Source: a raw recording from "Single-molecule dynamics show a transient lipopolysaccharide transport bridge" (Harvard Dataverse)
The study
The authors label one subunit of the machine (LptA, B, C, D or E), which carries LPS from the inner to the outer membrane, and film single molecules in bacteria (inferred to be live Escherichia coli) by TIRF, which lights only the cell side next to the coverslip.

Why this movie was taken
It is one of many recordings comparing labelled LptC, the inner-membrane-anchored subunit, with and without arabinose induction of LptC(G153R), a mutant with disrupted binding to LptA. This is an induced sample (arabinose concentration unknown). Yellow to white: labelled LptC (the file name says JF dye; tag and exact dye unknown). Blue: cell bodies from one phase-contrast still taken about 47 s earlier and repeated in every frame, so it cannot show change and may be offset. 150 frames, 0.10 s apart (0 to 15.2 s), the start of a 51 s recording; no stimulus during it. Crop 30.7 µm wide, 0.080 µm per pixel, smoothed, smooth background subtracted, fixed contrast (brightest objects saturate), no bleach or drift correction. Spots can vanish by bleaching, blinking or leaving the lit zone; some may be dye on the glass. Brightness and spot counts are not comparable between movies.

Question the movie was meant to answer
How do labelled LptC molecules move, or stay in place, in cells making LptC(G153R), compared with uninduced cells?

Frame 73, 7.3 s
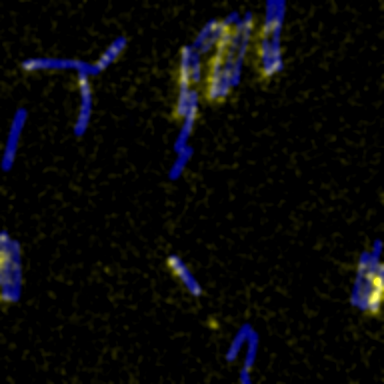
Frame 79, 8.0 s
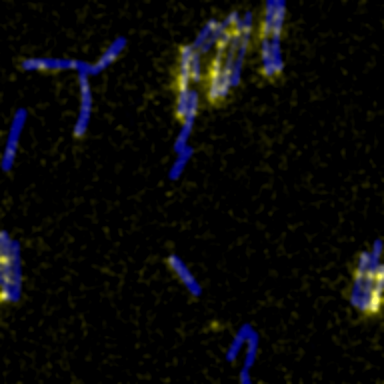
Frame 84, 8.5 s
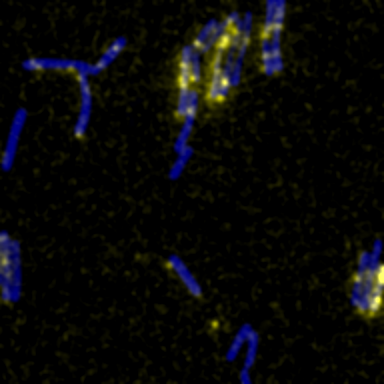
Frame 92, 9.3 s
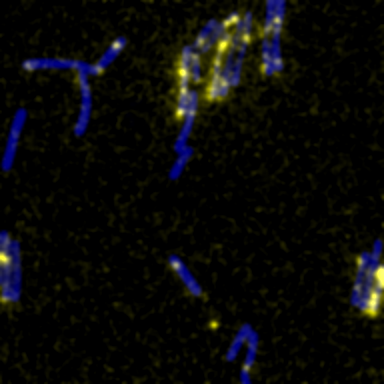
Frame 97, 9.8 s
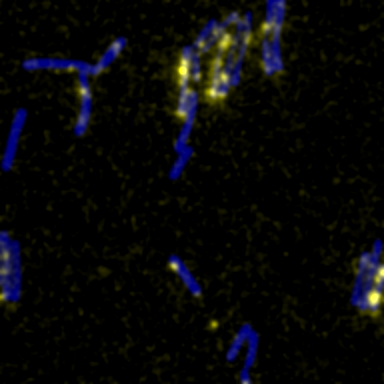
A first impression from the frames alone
One LptC molecule may go held, creeping, then held again. Seen in frames: LptC stays near the upper pole (6.5-8.9 s), moves gradually about 1 µm inward (9.0-11.5 s), then stays near mid-cell for about 2.4 s (to 13.9 s). Because the cell is sparse and the path gradual, one molecule is plausible. Inference: this could be loss of a bridge, travel as unbridged or partly engaged LptC, and recapture. That would show bridge turnover in one molecule in cells making the weak LptA binder. The creeping state is slower than expected for free LptC, so it could instead be a larger complex throughout.

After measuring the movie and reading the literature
A travelling LptC spot never truly stood still
In one bacterium, one LptC spot moved about 1.3 micrometres from one end to the middle, but it was never motionless before or after, so this single track does not show a protein being held, released and caught again.

LptC sits in the inner membrane and joins LptA to form the bridge that carries LPS outward. A single LptC that stopped, wandered and stopped again might show a bridge breaking and re-forming. Two tests that claim needs cannot be run here: a second colour marking the partner, and brightness steps on raw frames. A third, whether the spot really stands still, came out against it.

The journey is real in this one cell. The spot goes from the upper pole (-1.42 um) to mid-cell (-0.09 um) over frames 69-137, while an off-cell spot stays put.

The stops are not real stops. None of 50 twenty-frame windows was static in both directions, against 131 of 131 for the off-cell spot. At the pole the molecule is quiet along the cell but wanders 0.4 um across it. Because the image is a projection and the cell ends there, axial quiet at a pole is weak evidence of binding.

Is one slow random walk enough? Usually: with noise at or near that of the glass spot, p ranges from 0.10 to 0.57, and the test finds simulated static holds every time. But several measurements lean the other way. Assuming larger noise, p falls to about 0.04 in three of four settings. At the reader's own breakpoints the shift is larger than chance gives (p = 0.0023), and its full pattern never appeared in 20,000 walks, though it was chosen after seeing the track. Axial MSD rises faster than linearly. Slow but mobile 'holds' would be detected in only 27-67% of simulations. Persistent motion or a change of mobility is therefore not excluded.

One molecule is also inferred, not shown. Two or three spots share the cell in frames 59-77, and the path shifts quickly at frames 88-90 while dim.

In all six movies, 0 of 173 long tracks showed a strict hold-shift-hold. Travel of 1 um or more occurred in 50 of 239 tracks, induced and uninduced. Some tracks were flagged as changing mode (22 of 104), but crowding prevents a claim.

The source paper could not be opened; its title already says the bridge is transient. The nearest work opened reports slow diffusion of other inner-membrane proteins. I give ordinary diffusion of one particle 55%, persistent or changing motion 22%, joined molecules 14%, and release with recapture 8%. The claim extends to this one track only.

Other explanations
1. Persistent or changing motion of one particle (partly engaged complex, envelope motion), about 22%. For: points (a)-(c). Against: default tests not significant; neighbouring lower-pole spots move both ways.
2. Different molecules joined, about 14%. For: crowded cell, fast shift at frames 88-90 with a dim frame 89 (peak 73), broad bright frames, locally preferred two-spot fits in about a quarter of frames, not calibrated. Against: nearly gap-free path, like intensity in the phases.
3. Bridge loss, travel and recapture of one LptC, about 8%. For: axially quiet start, mobile holds not excluded. Against: no static window (0 of 50), across-cell motion fastest in the first 'hold', no partner signal.
4. Stage drift, about 1%: glass spot still.

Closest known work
Nearest opened: PMC4276291 (passages). Same: slow lateral diffusion of E. coli inner-membrane proteins, partly by TIRF tracking (helix1021-GFP tracks 0.05-0.40 um2/s; TatA-GFP 0.13 by FRAP). Differs: other proteins, faster than the 0.025 um2/s here. Left as new: nothing secure; only one slow, possibly persistent LptC path.
PMC12498426 (opened in passages): cites the source for LPS stabilising the bridge in vivo and extending its lifetime; itself in vitro NMR, no tracking.
PMC5147803 (opened in passages): confined single-molecule motion of TonB and FepA in E. coli; other proteins.
PMC13742822 (opened, only a short text with no match): LptB2FGC-LptH structures.
PMC10842706 (source): not openable.

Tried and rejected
Drift, repeated frames (none identical) and saturation (1 of 70 frames) rejected. First crop cut off the upper cell, replaced in a check. Two-spot fits within about 0.6 um overfit easily; used only as a weak point for rival 2. Median D from automated tracks not used to compare conditions: no cell segmentation, possible dye on glass. Mode-change flags not used as proof.
Could the data handling have made it? Projection: partly; motion over the curved cell and polar cap is foreshortened, so a polar spot can look still along the axis, and TIRF hides the far side. The 0.1 s exposure blurs steps and display smoothing adds to fit noise, but neither makes a 1.3 um path. The crop was chosen as spot-rich, the excerpt is 15 of 51 s, and the track was picked by eye, so an unusual path is favoured.

